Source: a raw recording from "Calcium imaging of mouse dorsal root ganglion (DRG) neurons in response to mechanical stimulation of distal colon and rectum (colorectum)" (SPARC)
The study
The authors keep mouse DRGs (T12 to S1) connected to the colorectum ex vivo in warm Krebs solution, stimulate the colorectum mechanically (distension, mucosal shear) and then chemically, and image the ganglia to characterise colorectal afferents and where they lie.

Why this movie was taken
It is one of many recordings, not chosen for what it shows. It films the S1 ganglion of mouse 20200828 (zymosan group; sex and age not given). VGLUT2 sensory neurons express the calcium sensor GCaMP6f (brighter when calcium rises); widefield. From the file name, the stimulus is probably graded colorectal distension (steps from 15 to 60 mmHg); onset times are not recorded. Only a small share of a ganglion's neurons serve the colon. Left: fluorescence, reduced in size. Right: the same field aligned, each spot's rise over baseline relative to its surroundings (black none, white 7%), lightly smoothed; it hides field-wide changes, and movement, focus shifts or debris can light it up; rings or crescents are probably dust. One frame in 7 of 1225 was kept (175), so brief events can be missed. No time stamps or scale; complete recordings last about 30 to 35 s.

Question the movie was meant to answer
Do any neurons in this ganglion change their calcium signal during the recording, and if so which, when and for how long?

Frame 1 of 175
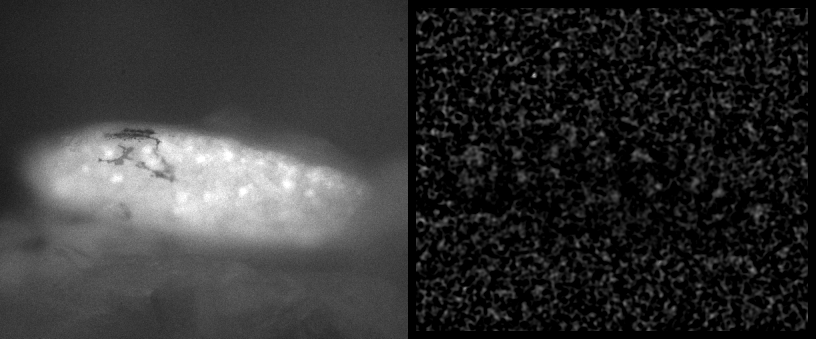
The S1 ganglion houses the cell bodies of sensory neurons whose single axon splits, one branch running to peripheral targets and the other to the spinal cord. In colonic afferents, stretch of the gut wall is known to open mechanosensitive channels in the endings and trigger spikes. When spikes invade the soma, voltage-gated calcium channels let calcium in, and GCaMP6f brightens within a fraction of a second, then fades over a second or so as calcium is pumped out or buffered. The experiment asks which few VGLUT2 somata answer a colorectal stimulus, probably stepped distension; zymosan, an inflammatory agent, may have sensitised them.

At this moment the neurons look largely at rest. The ganglion glows throughout, with scattered brighter round somata, but resting brightness mixes sensor expression, depth and baseline calcium, so it does not identify active cells. Much of the diffuse glow is probably out-of-focus neurons and fibres. The dark branched cells or vessels on the surface are probably capsule melanocytes, which would mask neurons beneath.

The change map shows only faint patches within the ganglion, barely above noise, and no convincing soma-shaped rise. Its sharpest speck lies outside the ganglion, so it cannot be one of its neurons.

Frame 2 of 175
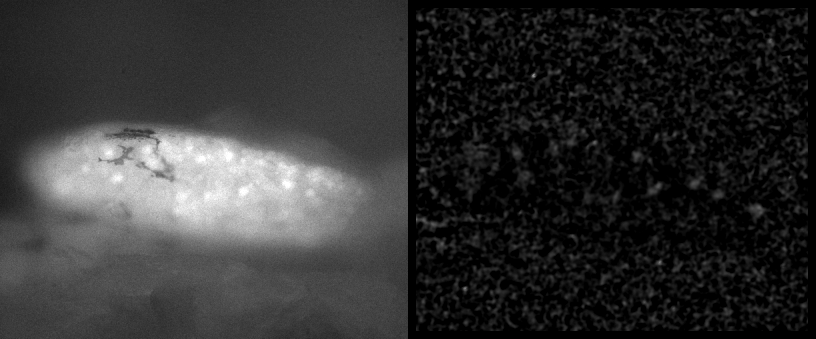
The ganglion still looks close to rest, with no neuron showing a clear calcium rise in this step, probably about 0.2 s if this is a full-length recording. A few faint, soma-sized patches do recur in the tapering half of the ganglion, and several lie on somata that were already bright. The first note's "barely above noise" was therefore slightly too dismissive for these, although they stand out mainly because the surrounding noise has dropped.

Their persistence in place makes pure noise less likely, but they show no onset. These neurons could hold slightly raised calcium from spontaneous firing or earlier activity, since GCaMP6f signals outlast the spikes. Early bleaching or a small focus offset could produce the same weak excess over baseline. A fade or a sharp rise in individual somata would help separate these. The small speck outside the ganglion stays put and is probably debris.

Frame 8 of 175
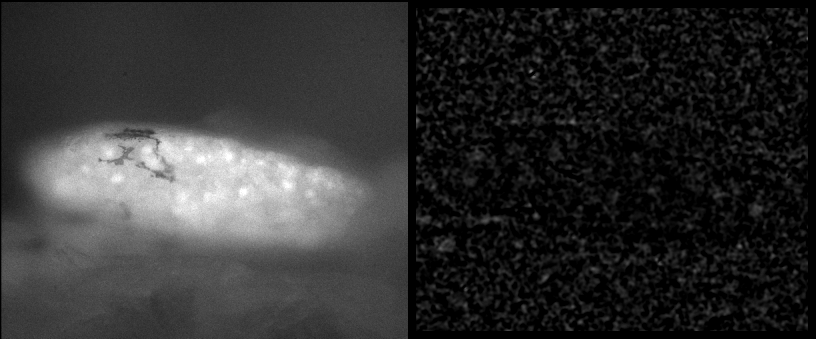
The S1 neurons stay close to rest, and none starts a calcium rise over this interval of roughly 1 s. The weak excess on somata in the tapering half instead fades in most of them; only one near the tip stays faintly above its surroundings. That is about how fast GCaMP6f dims after firing stops, so leftover calcium from earlier spikes being pumped out or buffered remains possible.

However, the scattered somata dim nearly together, and thin streaks build up along the ganglion's upper margin and near its lower edge, which a slight tissue shift would produce. Drift, a focus change or early bleaching therefore probably explains much of the fade, and the earlier patches should not be counted as responses. Without an onset, this fade cannot settle the question as the last note hoped. If colonic distension has begun, it has not visibly recruited any neuron in these sampled frames.

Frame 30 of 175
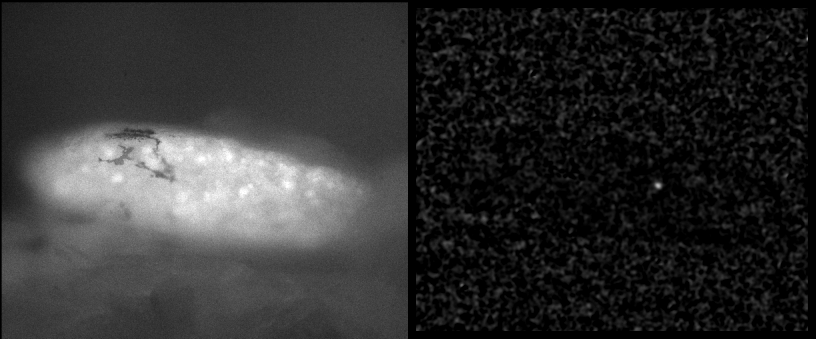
One S1 neuron has now begun to signal: a small round spot toward the tapering half of the ganglion, beside a soma that was already bright, shows the first convincing calcium rises. It appears at frame 9, peaks at 10 to 11 and fades into the noise by about 16. It returns at about frames 25 to 26, reaches a plateau by 27 and is strongest at 30. If this is a full-length recording, the first transient lasts a little over 1 s, and the second begins about 2 s after it ends.

The quick first rise and slower fade fit a single spike or short burst invading the soma, with calcium then cleared. The second is held for several frames, so a few spikes probably follow one another. The first begins one sampled frame after the ganglion shifts slightly, at frame 8; distension could have moved the tissue and excited the ending together. A shift alone is unlikely to make the spot, because neighbouring bright somata do not light up with it. Its small size suggests a small-diameter neuron, though only part of the cell may be in focus.

Spontaneous firing, perhaps promoted by zymosan, remains possible. No other neuron clearly joins in, so recruitment is not widespread.

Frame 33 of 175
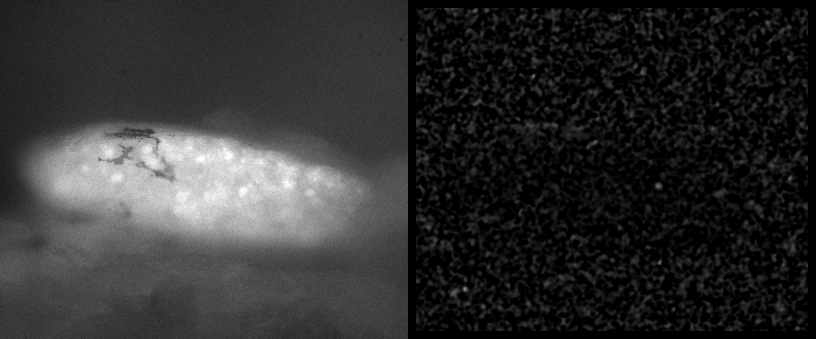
The active S1 neuron is now recovering from its second calcium transient. Its signal stays about as strong for one further sampled frame, then dims through the next two; at frame 33 the soma has lost a little under half of its peak rise and still stands clearly above the noise. If this is a full-length recording, that takes about 0.4 s. A smooth fade at a fixed site fits a soma whose spikes have stopped or slowed, with calcium being buffered and pumped out while GCaMP6f releases it. The sensor's own off-rate probably sets part of this pace, so spike number cannot be read from it.

The fade coincides with a small movement of the ganglion back toward its position before frame 8. If the earlier shift marked the start of a distension, this could be its release, with the ending falling quiet as the gut wall slackens.

No second neuron joins in. A faint patch nearer the tip barely exceeds the noise, the streak along the upper margin reflects the tissue movement, and the specks beyond the ganglion are probably debris. One cell fading once still cannot distinguish distension-evoked from spontaneous firing.

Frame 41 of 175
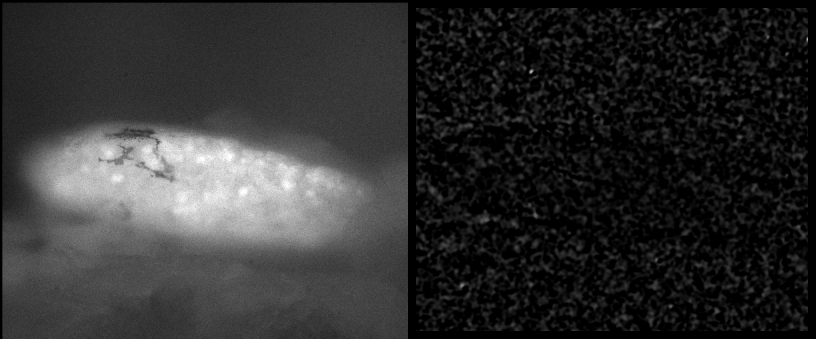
The active S1 neuron has returned to baseline: its spot is barely detectable at frame 34, lost in the noise by frame 36, and does not reappear in the sampled frames up to 41. Calcium from its second transient has evidently been cleared to below what GCaMP6f can show here. The cell adds no detectable burst for about 1 s if the recording is full length, so its firing so far is intermittent rather than sustained.

No other neuron starts a rise. What changes instead, at about frames 40 to 41, is the tissue position: the streak along the upper margin breaks up, new streaks form near the lower edge, and the speck outside the ganglion splits and jumps, as dust fixed in the optics would when the field is realigned to a moving ganglion. The ganglion has now shifted at frame 8, moved back at about 32 to 33 and shifted again, an out-and-back pattern that would suit stepped colonic distension tugging it through its attached nerve. Gut contraction or bath flow could do the same, so this is only a possible second stimulus onset.

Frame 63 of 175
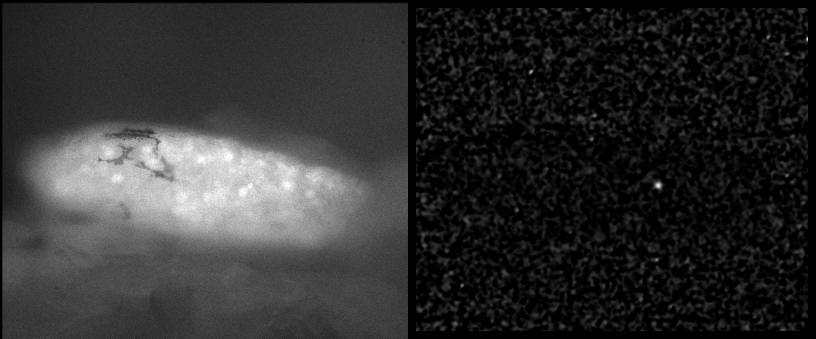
The active S1 neuron has switched from brief calcium transients to a prolonged rise. Its spot reappears at frame 42, strengthens to a peak around frame 57, sags at 60 to 62 and is still about 70% of peak at 63; the soma is now also visible in the plain fluorescence, beside its brighter neighbour. If the recording is full length, the rise has lasted about 4 s, whereas the second transient was back in the noise about 0.8 s after it began to fall. One burst followed by slow sensor decay would not hold it up this long, so repeated spikes are probably bringing in calcium about as fast as it is cleared, although short dips could be missed. In this kind of preparation, GCaMP6f transients follow single spikes up to about 4 Hz and merge into a raised plateau by 8 Hz [PMC6513768].

Sustained firing would suit a slowly adapting colonic afferent during a held distension step, and it begins one or two sampled frames after the tissue shift at frames 40 to 41. The ganglion stays in its shifted position throughout, but the spot grows over 15 frames rather than appearing with the shift, and no similar soma lights up, which argues against movement as the cause. Ongoing spontaneous discharge remains possible. No other neuron clearly joins in.

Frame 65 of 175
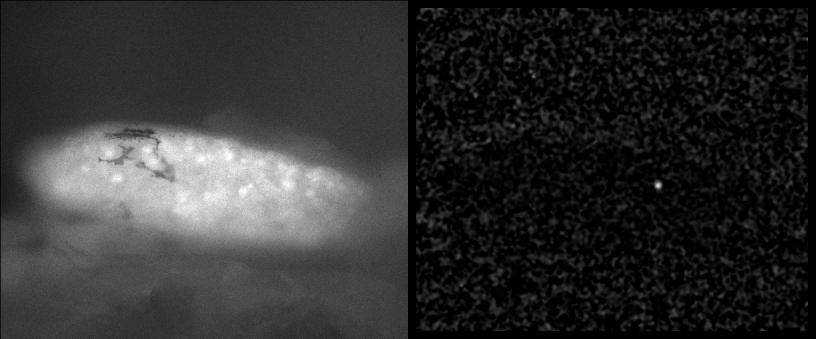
The active S1 neuron holds its prolonged calcium rise. Its spot stays nearly as strong through frames 64 and 65, so the rise has now lasted roughly 4 to 4.5 s if the recording is full length. Over the same number of frames, the second transient had already dimmed clearly, so spikes are probably still replacing the calcium that the soma pumps out or buffers. The level remains below the peak near frame 57, which could be early adaptation of the ending or fewer spikes, but nothing in these two frames shows the end of firing.

The specks outside the ganglion fade or split by frame 65, and faint texture appears near the upper margin, so the tissue is probably starting to move back. The soma's signal stays in place and about as bright through this, which further supports a real calcium rise rather than a movement effect. No other neuron starts a rise, so activity remains confined to one visible cell.

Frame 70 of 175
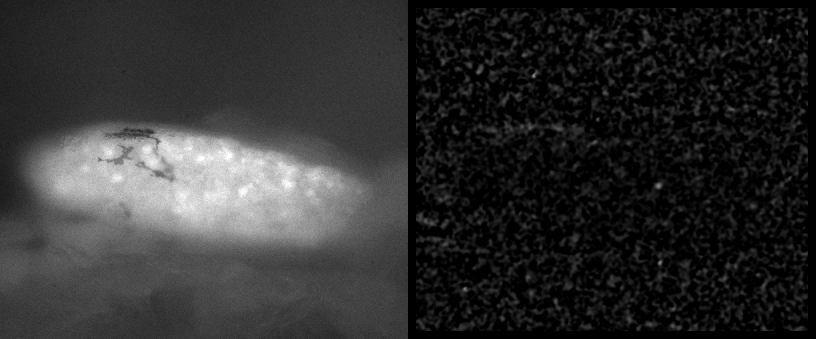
The active S1 neuron is now coming down from its prolonged calcium rise. Its spot brightens slightly at frame 66, is still strong at 67, then dims at each step; at frame 70 it is about half as strong as at 66 and still clear. The rise therefore held for about 4.5 to 5 s, and has lost half its strength over the last 0.6 s or so if the recording is full length. That is close to the pace of the second transient's fade, so firing has probably stopped or slowed sharply, letting pumps and buffers outrun calcium entry.

The upper-margin streak strengthens from frame 66 as the ganglion moves back from the position it took at frames 40 to 41, and the fade starts two or three sampled frames later. That order would suit release of a pressure step followed by calcium clearance. Adaptation of the ending, or the end of a spontaneous burst, could look the same, and a focus shift may add to the dimming.

No other neuron starts a rise; the new speck below the ganglion lies outside it and is probably debris.

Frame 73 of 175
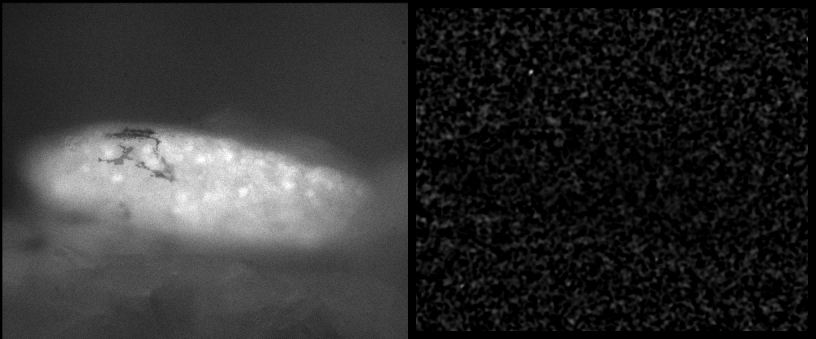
The active S1 neuron has nearly finished recovering from its prolonged calcium rise. Its soma is still above its surroundings at frame 71, faint at 72 and barely separable from the noise at 73. If the recording is full length, the whole rise, from its return at frame 42, has lasted roughly 5.5 to 6 s, and the final fall from about frame 67 takes a little over 1 s. With spikes probably stopped or sparse, pumps and buffers have brought calcium close to the limit of what GCaMP6f can show here, though occasional single spikes could go undetected.

The upper-margin streak weakens and disappears over the same frames, and by frame 73 the ganglion has shifted out again. The soma does not brighten again as the streak clears, so calcium clearance explains the fade better than movement does. No other neuron starts a rise, and the brightening speck lies outside the ganglion, probably debris. If these shifts follow pressure steps, another has just begun, but the neuron has not yet answered it.

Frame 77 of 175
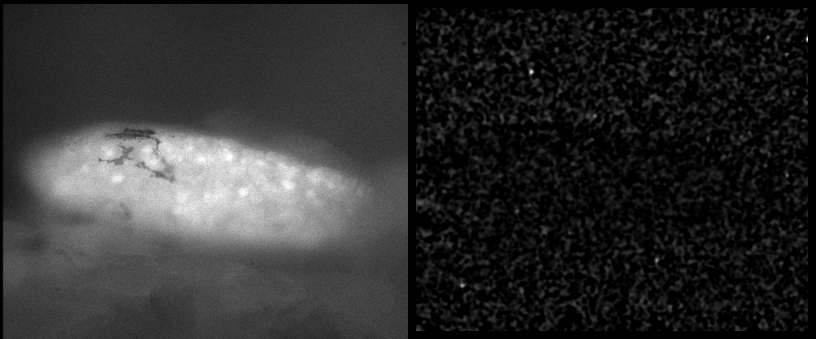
The active S1 neuron stays at baseline, with no spot at its site from frame 74 to 77. The prolonged discharge is therefore not followed by a detectable afterburst, at least for about 0.8 s if the recording is full length. This steadies the earlier reading that spikes have stopped or become sparse, though isolated ones may be too weak to detect. The silence is still shorter than the gap between the first two transients, so it does not show that the cell has finished firing, or that a distension step has ended.

No other neuron starts a rise, and the somata inside the ganglion remain within the noise. The specks that sharpen over these frames all lie beyond its edges, including one just above the upper margin and one below the lower edge. They change together while the ganglion's position shifts slightly, so they are probably debris or fixed dust, not neuronal calcium.

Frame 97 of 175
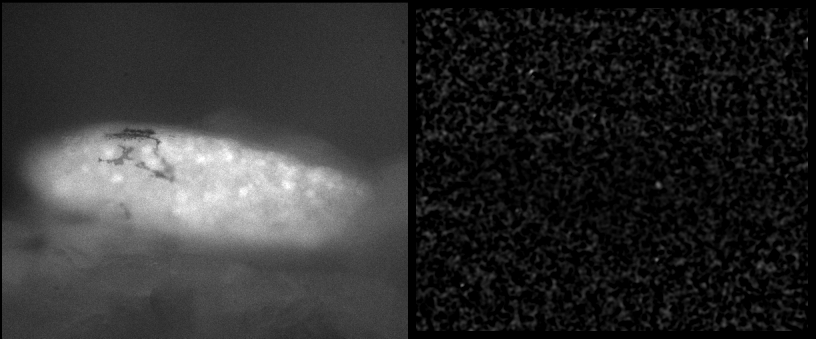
The active S1 neuron is silent only briefly, then fires in short, separate bouts. A weak transient comes at frames 78 to 80, and a fainter possible one at 84 to 86. A clear one then rises at frames 90 to 91, about as strong as the very first transient, and fades by 95. Another is rising at 97. If the recording is full length, the fully quiet gap after the prolonged rise was only about 0.5 s, and the clear transient lasts about 1 s. Single spikes or short bursts, with calcium mostly cleared between them, would fit; the cell has not returned to sustained firing.

The ganglion stays in its shifted position from frame 73 until about 97. If that marks another held distension, the ending answers it more weakly than the last, perhaps because it is still adapted or less excitable after the long discharge, but spontaneous firing remains possible. The transients come while the tissue and the specks outside are steady, so movement is unlikely to explain them. No other neuron clearly joins in.

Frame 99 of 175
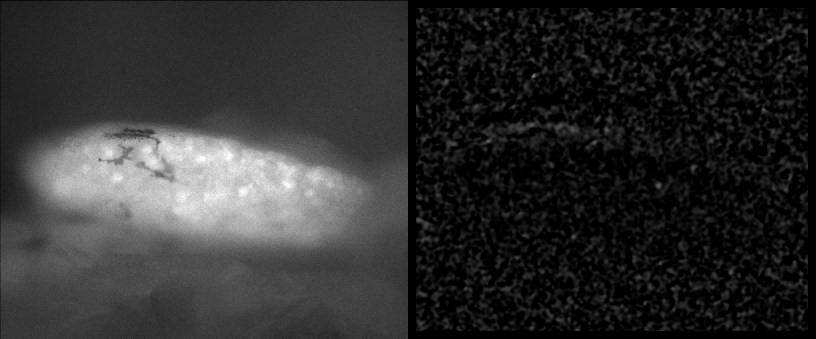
A second S1 neuron now begins to signal. A faint compact spot nearer the tip, about four soma widths from the first active cell, appears at frame 98 and is a little stronger at 99, already above every other site in this part of the ganglion; at rest this soma shows no excess. Calcium is probably entering it after a few spikes, although two weak frames are not enough to judge how long it will last.

The first active neuron peaks in its own small rise at frame 98 and is weaker but still visible at 99. A short burst that has just ended would fit, with calcium starting to be buffered and pumped out. Its rise remains well below the prolonged one, so fewer spikes are probably reaching the soma.

The ganglion moves back at the same time, as a streak builds along its upper margin from frame 98. That could contribute to small changes in both spots, but the streak follows the edge rather than any soma and similar bright somata do not light up. If the movement marks release of a distension step, the second neuron would be starting as the pressure falls; chance spontaneous firing is equally possible.

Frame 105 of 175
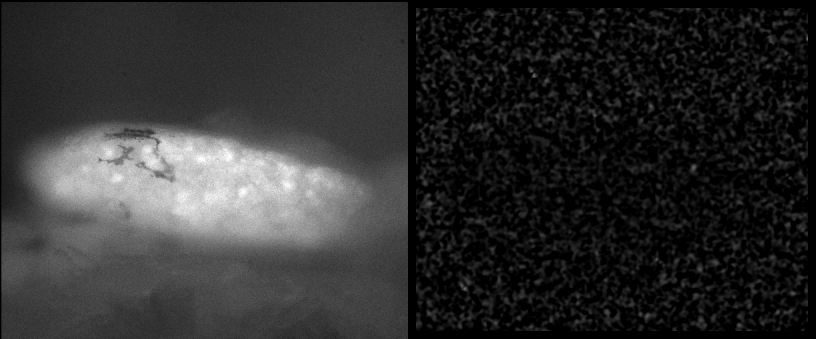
Two S1 neurons now carry raised calcium together. The second neuron, nearer the tip, keeps strengthening to frame 101 and holds close to that level through 105, at least 1.2 s after its first trace if the recording is full length. A steady level of this length points to a few repeated spikes rather than one. The first active neuron adds one more small transient, peaking at frame 102, and is almost in the noise by 105. Firing there has not returned to the earlier sustained kind.

The two cells do not rise and fall in step: the first dims at frames 99 to 100 and again from 103, while the second climbs and then stays up. They probably receive separate trains of spikes from their own endings rather than one shared artefact.

The upper-margin streak fades and is gone at 105, when the speck outside the ganglion also splits, so the tissue has probably begun to shift again. The second soma's signal spans these frames with little change, which favours calcium over movement. Most of it falls while the ganglion is back toward its resting position, so it is not obviously driven by a held distension.

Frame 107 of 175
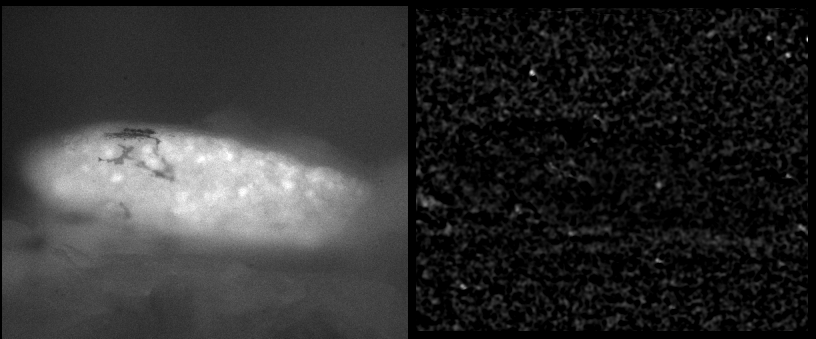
The first active S1 neuron begins another calcium rise just as the ganglion moves. Its site is faint at frames 105 and 106, then a clear small round spot stands beside the bright neighbouring soma at 107. A new spike or short burst letting calcium into the soma would fit, but one clear sampled frame is not enough to tell its size or duration.

The tissue shift comes first: at frame 106 the upper margin darkens and the ganglion slips slightly out of focus, and by 107 streaks appear near the lower edge and around the pigmented cells, while specks outside the ganglion sharpen. Softer focus should weaken a small spot rather than create one, and similar bright somata do not light up. The prolonged rise also followed an outward shift, at frames 40 to 41, and the first transient followed the one at frame 8, so a distension that tugs the nerve while exciting the ending becomes more likely.

The second neuron, nearer the tip, dims over the same frames and is in the noise at 107. Its fade is smooth and began before the shift was complete, so calcium clearance after its spikes stop is the simpler explanation.

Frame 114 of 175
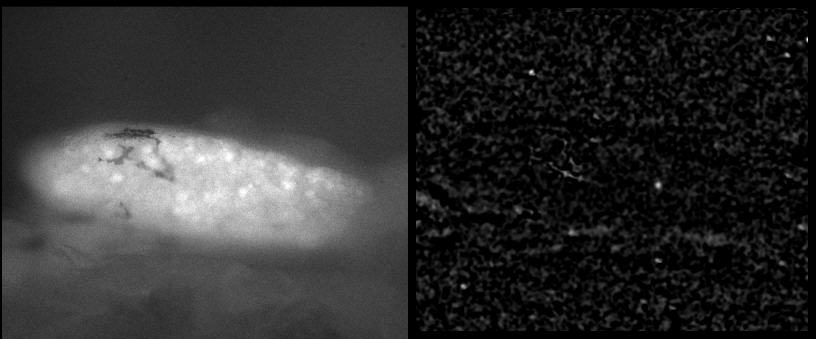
The active S1 neuron beside the bright soma has indeed begun another calcium rise, now firmer than the single frame at 107 allowed. Its spot strengthens through frame 108, is clearly bright by 109 and stays so to 113; it is somewhat weaker at 114. If the recording is full length, the soma has been raised for about 1.3 s, already as long as the second transient before it faded. Repeated spikes are therefore probably replacing calcium as it is cleared, so the cell seems to have returned to sustained firing after its scattered brief transients.

Thin lines sharpen along the pigmented cells, probably because these dark processes blur as the ganglion leaves the plane of focus and so look less dark than before. The lines and the lower-edge streaks are not neuronal recruitment. The soma brightens as a compact spot while similar neighbours do not, making movement a poor explanation. The second neuron stays quiet. The ganglion stays displaced, further than before, which would suit a new and stronger distension step holding the ending under stretch.

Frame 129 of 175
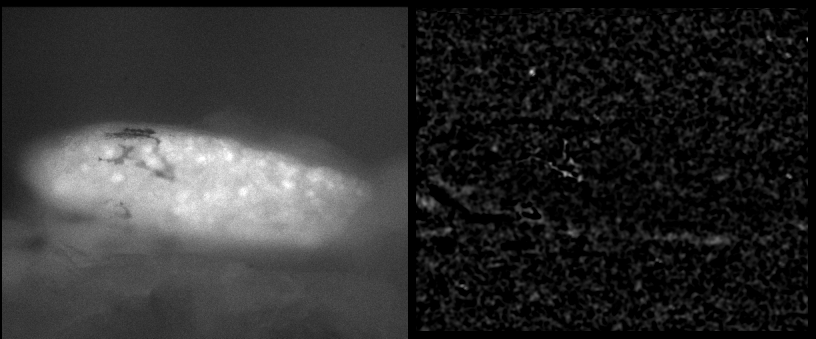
The active S1 neuron sustains its new calcium rise and then ends it. Its spot stays bright at frames 117 and 119, dips at 121 to 122, is strong again at 124, then weakens from 126 and is only faint at 129. If the recording is full length, the rise lasted about 4 s from frame 107 and most of the fall took under 1 s. Spikes probably kept replacing calcium, with a brief lull near 121 and a second burst after it, then stopped or became sparse so pumps and buffers could clear it.

The soma begins to dim two or three sampled frames before the ganglion starts to move back at about 129, so movement does not easily explain the fall. If the displacement reports a held distension, the ending probably adapted shortly before the pressure was released. The displaced period is about as long as the one that accompanied the earlier prolonged rise, which suits two held distension steps better than chance bursting, though it does not prove it.

No second neuron joins in: the cell nearer the tip stays quiet, a faint patch in the blunt half flickers near the noise, and the lines along the pigmented cells still reflect the loss of focus.

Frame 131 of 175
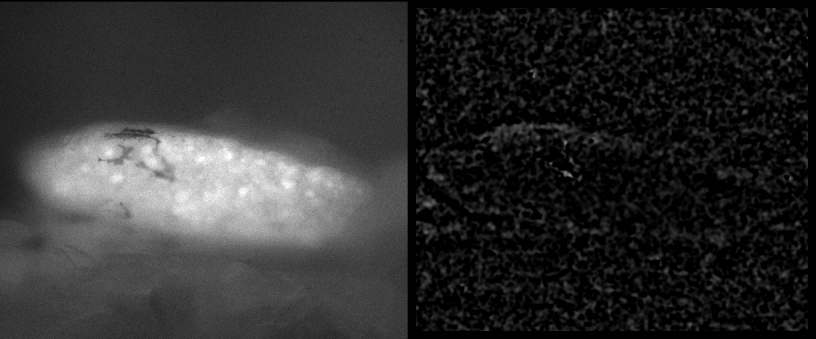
The active S1 neuron falls silent after its second prolonged rise: its site is at the noise in frame 130 and empty in 131. Calcium entry has not detectably resumed, though isolated spikes could be missed.

The ganglion itself moves instead. A band builds along its upper margin, while the lower-edge streaks and the lines along the pigmented cells weaken together, as the tissue returns toward its earlier position and focus. The neuron had already dimmed before this movement, so the shift does not explain its silence.

Release of a colorectal pressure step, letting a tugged ganglion relax just after the ending has adapted, would fit this order; bath flow or muscle contraction could move it too. The band follows the tissue edge rather than any soma, so no second neuron joins in.

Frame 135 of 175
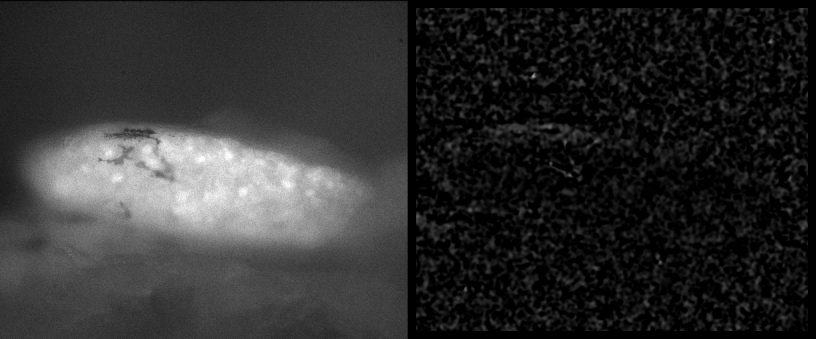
The active S1 neuron stays silent, with no spot at its site from frame 132 through 135. Its quiet period since the second prolonged rise is now about 1.2 s if the recording is full length. Calcium has stayed cleared, so firing has probably stopped or become too sparse for GCaMP6f to show. The gap between its second transient and the first prolonged rise was about as long, so this silence does not yet mean the cell has finished, and it still fits either released distension or the gap between spontaneous bursts.

The ganglion appears to be settling after its last shift: the broad band along the upper margin thins over these frames without spreading to the neurons, and the bright lines beside the pigmented cells persist but narrow as focus recovers. This gradual easing brings no new calcium signal, so movement of this size does not by itself produce a spot at the active soma. No second neuron joins in, and the specks sharpening at frame 135 lie outside the ganglion, probably debris.

